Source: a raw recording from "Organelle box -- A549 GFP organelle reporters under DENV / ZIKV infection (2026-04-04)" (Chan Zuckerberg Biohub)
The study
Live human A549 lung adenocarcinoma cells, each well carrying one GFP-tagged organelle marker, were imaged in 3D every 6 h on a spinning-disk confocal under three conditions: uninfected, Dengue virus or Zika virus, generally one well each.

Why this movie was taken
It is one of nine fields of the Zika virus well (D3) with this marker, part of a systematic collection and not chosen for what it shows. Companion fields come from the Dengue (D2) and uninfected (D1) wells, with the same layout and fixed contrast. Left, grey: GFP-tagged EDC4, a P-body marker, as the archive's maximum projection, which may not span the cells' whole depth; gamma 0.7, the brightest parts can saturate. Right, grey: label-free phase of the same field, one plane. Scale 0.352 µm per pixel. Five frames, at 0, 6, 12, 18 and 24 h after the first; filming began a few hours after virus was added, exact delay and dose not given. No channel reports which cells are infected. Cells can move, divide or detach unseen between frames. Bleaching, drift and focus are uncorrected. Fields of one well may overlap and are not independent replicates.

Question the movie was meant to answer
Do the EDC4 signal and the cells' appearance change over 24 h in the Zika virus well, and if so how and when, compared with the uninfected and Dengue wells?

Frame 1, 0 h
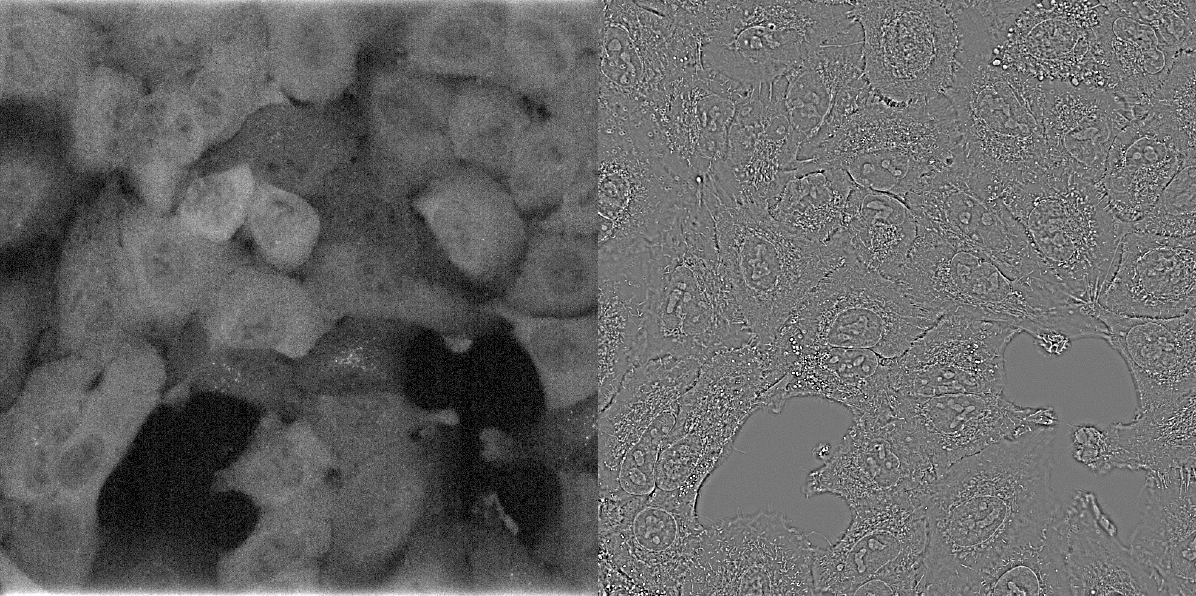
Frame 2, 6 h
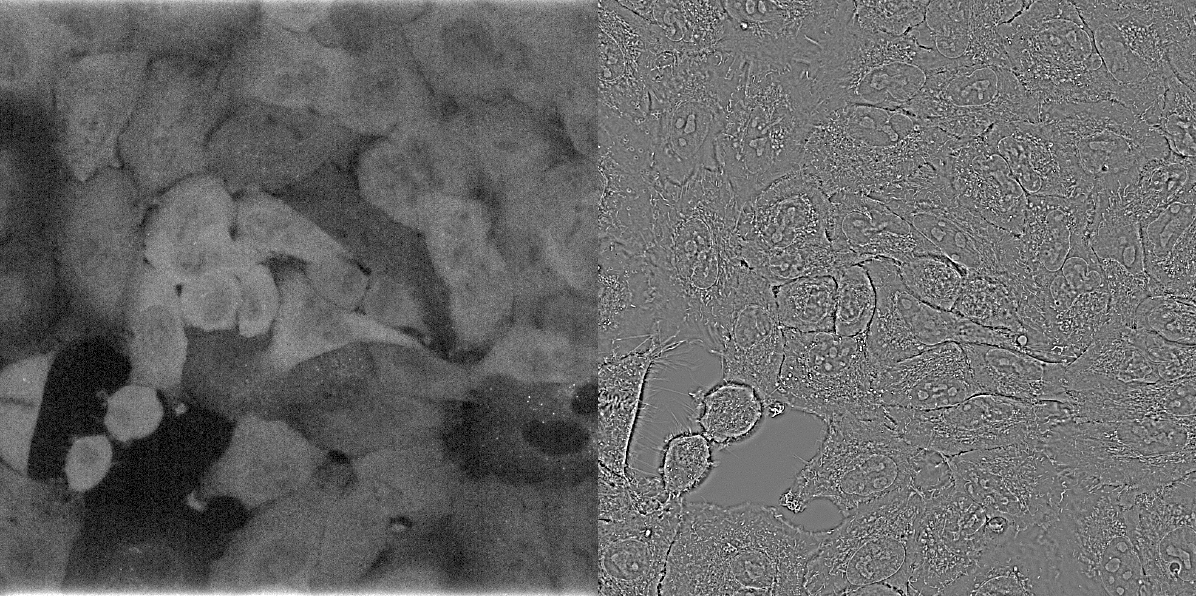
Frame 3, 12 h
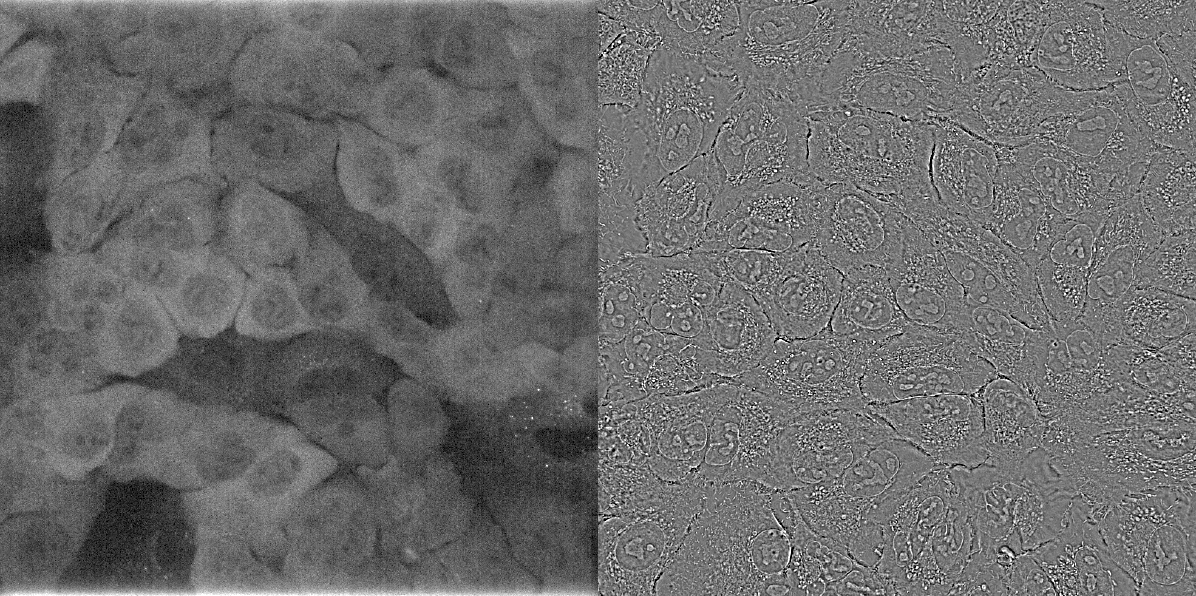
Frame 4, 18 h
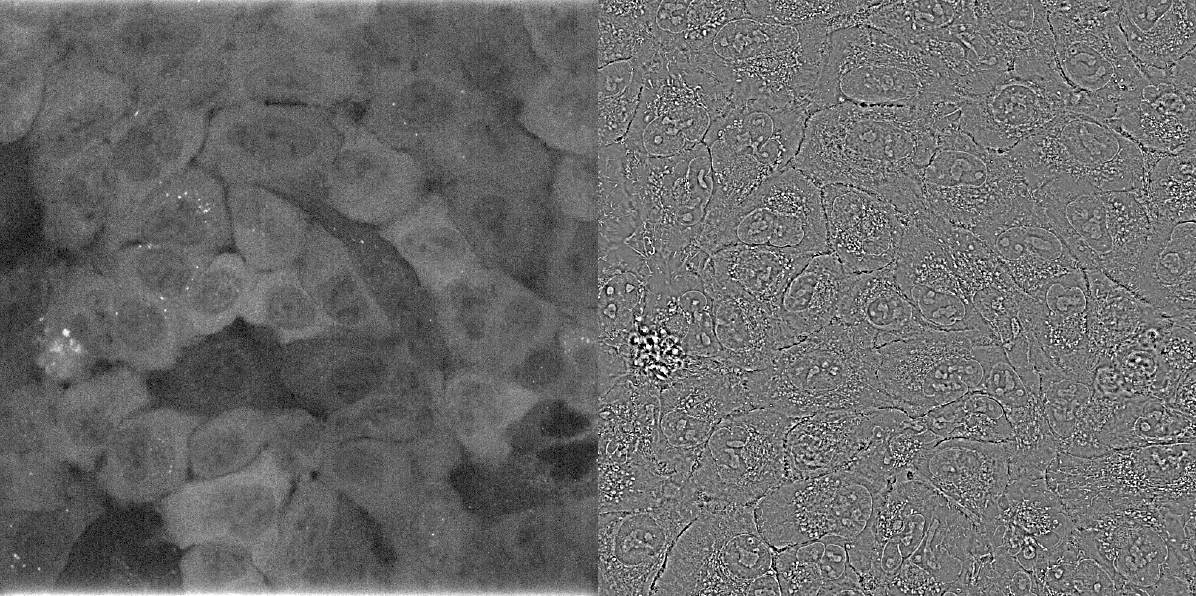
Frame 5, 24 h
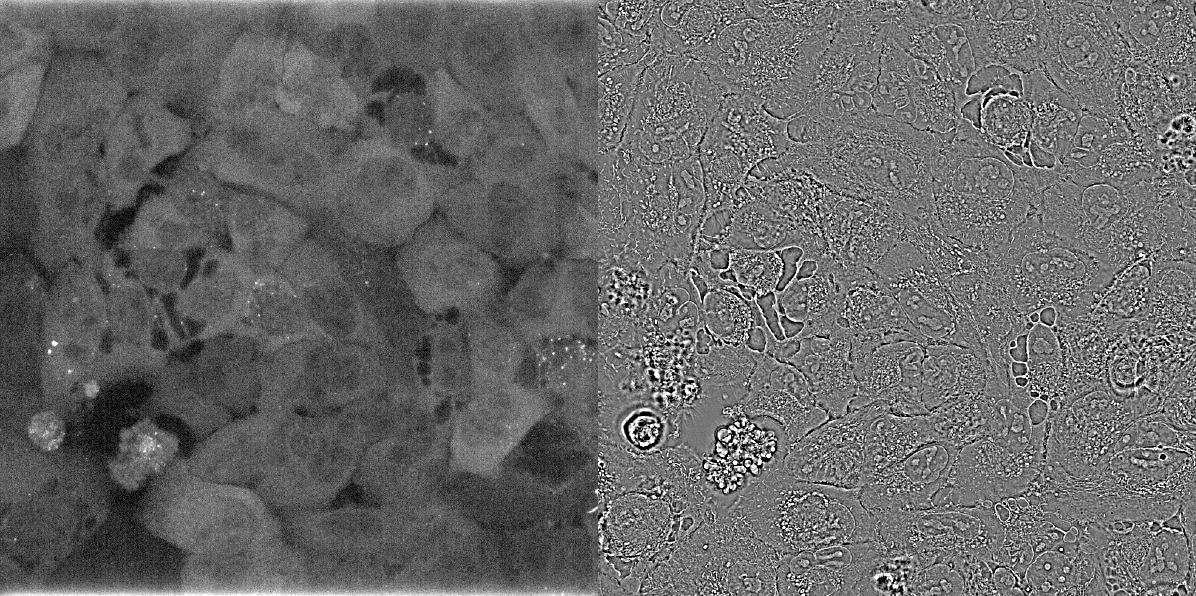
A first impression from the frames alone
The neighbourhood that gains EDC4 foci at 18 h is where contacts open at 24 h. Seen: the densest new foci at 18 h lie in cells next to the collapsing cell. At 24 h the largest cluster of pockets occupies roughly the same part of the sheet, with newly bare substrate and a second blebbed mass just below. Upper right and right of centre, pockets also appear, but foci there were sparse at 18 h. Inference: EDC4 condensation may be an early stress sign in cells that later retract, through locally spreading infection or signals from a dying neighbour. The match is regional and not shown cell by cell, and one cluster could coincide by chance.

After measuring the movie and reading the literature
P-body spots before cell retraction: one cluster only
In one Zika-well field, four neighbouring lung cells that carried bright P-body dots at 18 h were edged by gaps at 24 h, but three other Zika fields show no such link, so this may be coincidence.

The claim that EDC4 foci announce retraction did not survive the test that matters most. In three other Zika fields, foci at 18 h are no closer to disturbed areas at 24 h than chance (29 foci, 30.7 expected, p=0.59). Blinded scoring and knowledge of infection could not be had, and that test is coarse because roughness includes blebs and debris.

What is seen in the main movie is nevertheless real. Discrete foci rise between 12 and 18 h (11 to 38 detections), against three in one Dengue and one uninfected field at 18 h. Outside the collapsing mass, 19 of 39 lie within 10.6 µm of the pockets of 24 h, 8.7 expected (p=0.034), while foci of other frames do not. The result is marginal: other radii give p from 0.008 to 0.082, and 0.12 without the left cluster. Displacements there are small, and four adjacent foci-bearing cells can be followed into the pocketed cluster; the upper-right pocketed cell also had foci first. By a nucleus-to-pocket distance, 6 of 8 cells with at least two foci and 8 of 37 others are near a pocket (p=0.007), but this is 2 of 4 against 5 of 32 outside the cluster (p=0.16), the cells are not independent, and one of the six is uncertainly tracked.

Two parts of the first reading fail. Foci are not concentrated beside the collapsing cell (1 of 39 within 35 µm, 3.2 expected). Nor do they foretell the death seen: the blebbed mass lies where a cell had one focus. A field 5 cell with about fifteen foci is intact six hours later, and a neighbour without foci gains them at 24 h without retracting.

I infer a coincidence of two late, well-wide changes as most likely, with a locally infected or stressed patch the main rival. Cause and mechanism are untested. The maximum projection may miss depth, so contraction could bring foci into view; GFP at the four cells did not rise by 18 h, though phase texture had risen slightly in some. Six-hour gaps hide the true order, and unblinded pocket boxes could have helped the match.

The record has no paper. The nearest opened work finds granules of a stress-granule protein in bystanders of calicivirus infection; in A549, P-bodies were reported unaffected by dsRNA responses. I found no report of EDC4 foci before retraction, among open papers only. Deciding it needs blinded tracking in all nine Zika and nine Dengue fields, finer time steps and an infection reporter.

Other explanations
1. A local infected or stressed patch producing both signs (about 35%). For: A-D adjacent; phase-rough area reaches 4.9-9.0% in 4 Zika fields at 24 h vs 2.3% in one Dengue and 0.03% in one uninfected field. Against: no repeat, no infection reporter, one well per condition.
2. Foci as a general early sign of later retraction or death (about 8%). For: 6 of 8 cells. Against: field 5 cell with about 15 foci intact and still with foci at 24 h; one focus at most in the cell that blebbed; cell I; cell E.
3. Signal from the dying neighbour (about 4%). Against: 1 of 39 foci within 35 µm of it, 3.2 expected; G is far away.
4. Optics (about 3%): contraction brings foci into a projection that may not span the cell. Against: GFP at A-D fell or held from 12 to 18 h (103-114 to 93-108). Partly for: phase roughness already rose a little in C (32.9 to 37.5), B (40.5 to 42.9), and G (29.3 to 35.8) by 18 h, before the rise to 49-60 at 24 h; A fell. These are fixed windows, not tracked cells.

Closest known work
Nearest opened: PMC8976915 (passages): feline calicivirus-infected cells signal bystanders to form stress-granule-like G3BP1 granules. Same: RNA granules near infected cells. Differs: virus, marker, no later retraction in the passages read.
PMC7008361 (passages): A549, dsRNA; heading says P-bodies are unaffected by dsRNA and RNase L responses. Differs: poly(I:C), no fate tracking.
PMC6613768 (passages): Zika disrupts arsenite-induced stress granules; its reference list includes interference with P-body assembly by West Nile and dengue products. Differs: no EDC4 or fate time course in the passages read.
PMC3088712 (abstract only): stress often raises P-body number. PMC7697661 (abstract only): Zika-induced death of neural progenitors.
Left as new: only the local order foci then pockets, in one cluster plus one cell.

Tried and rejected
Absolute foci threshold: swamped by noise. Automatic dark-area pocket mask: unspecific, 54 components in the uninfected field at 12 h vs 27-49 in Zika fields, so pockets were boxed by hand from phase. Phase-roughness test: main movie 27 of 30 vs 16.7 (p=0.004), but 0.61, 0.64, 0.23 in fields 4, 5, 0; it also catches blebs and debris, so it is not the same measure as the pockets. Proximity to the collapsing cell: no enrichment within 75, 100 or 150 px (p=0.68, 0.82, 0.46). Not run: blinded scoring, true tracking in all fields, infection status.

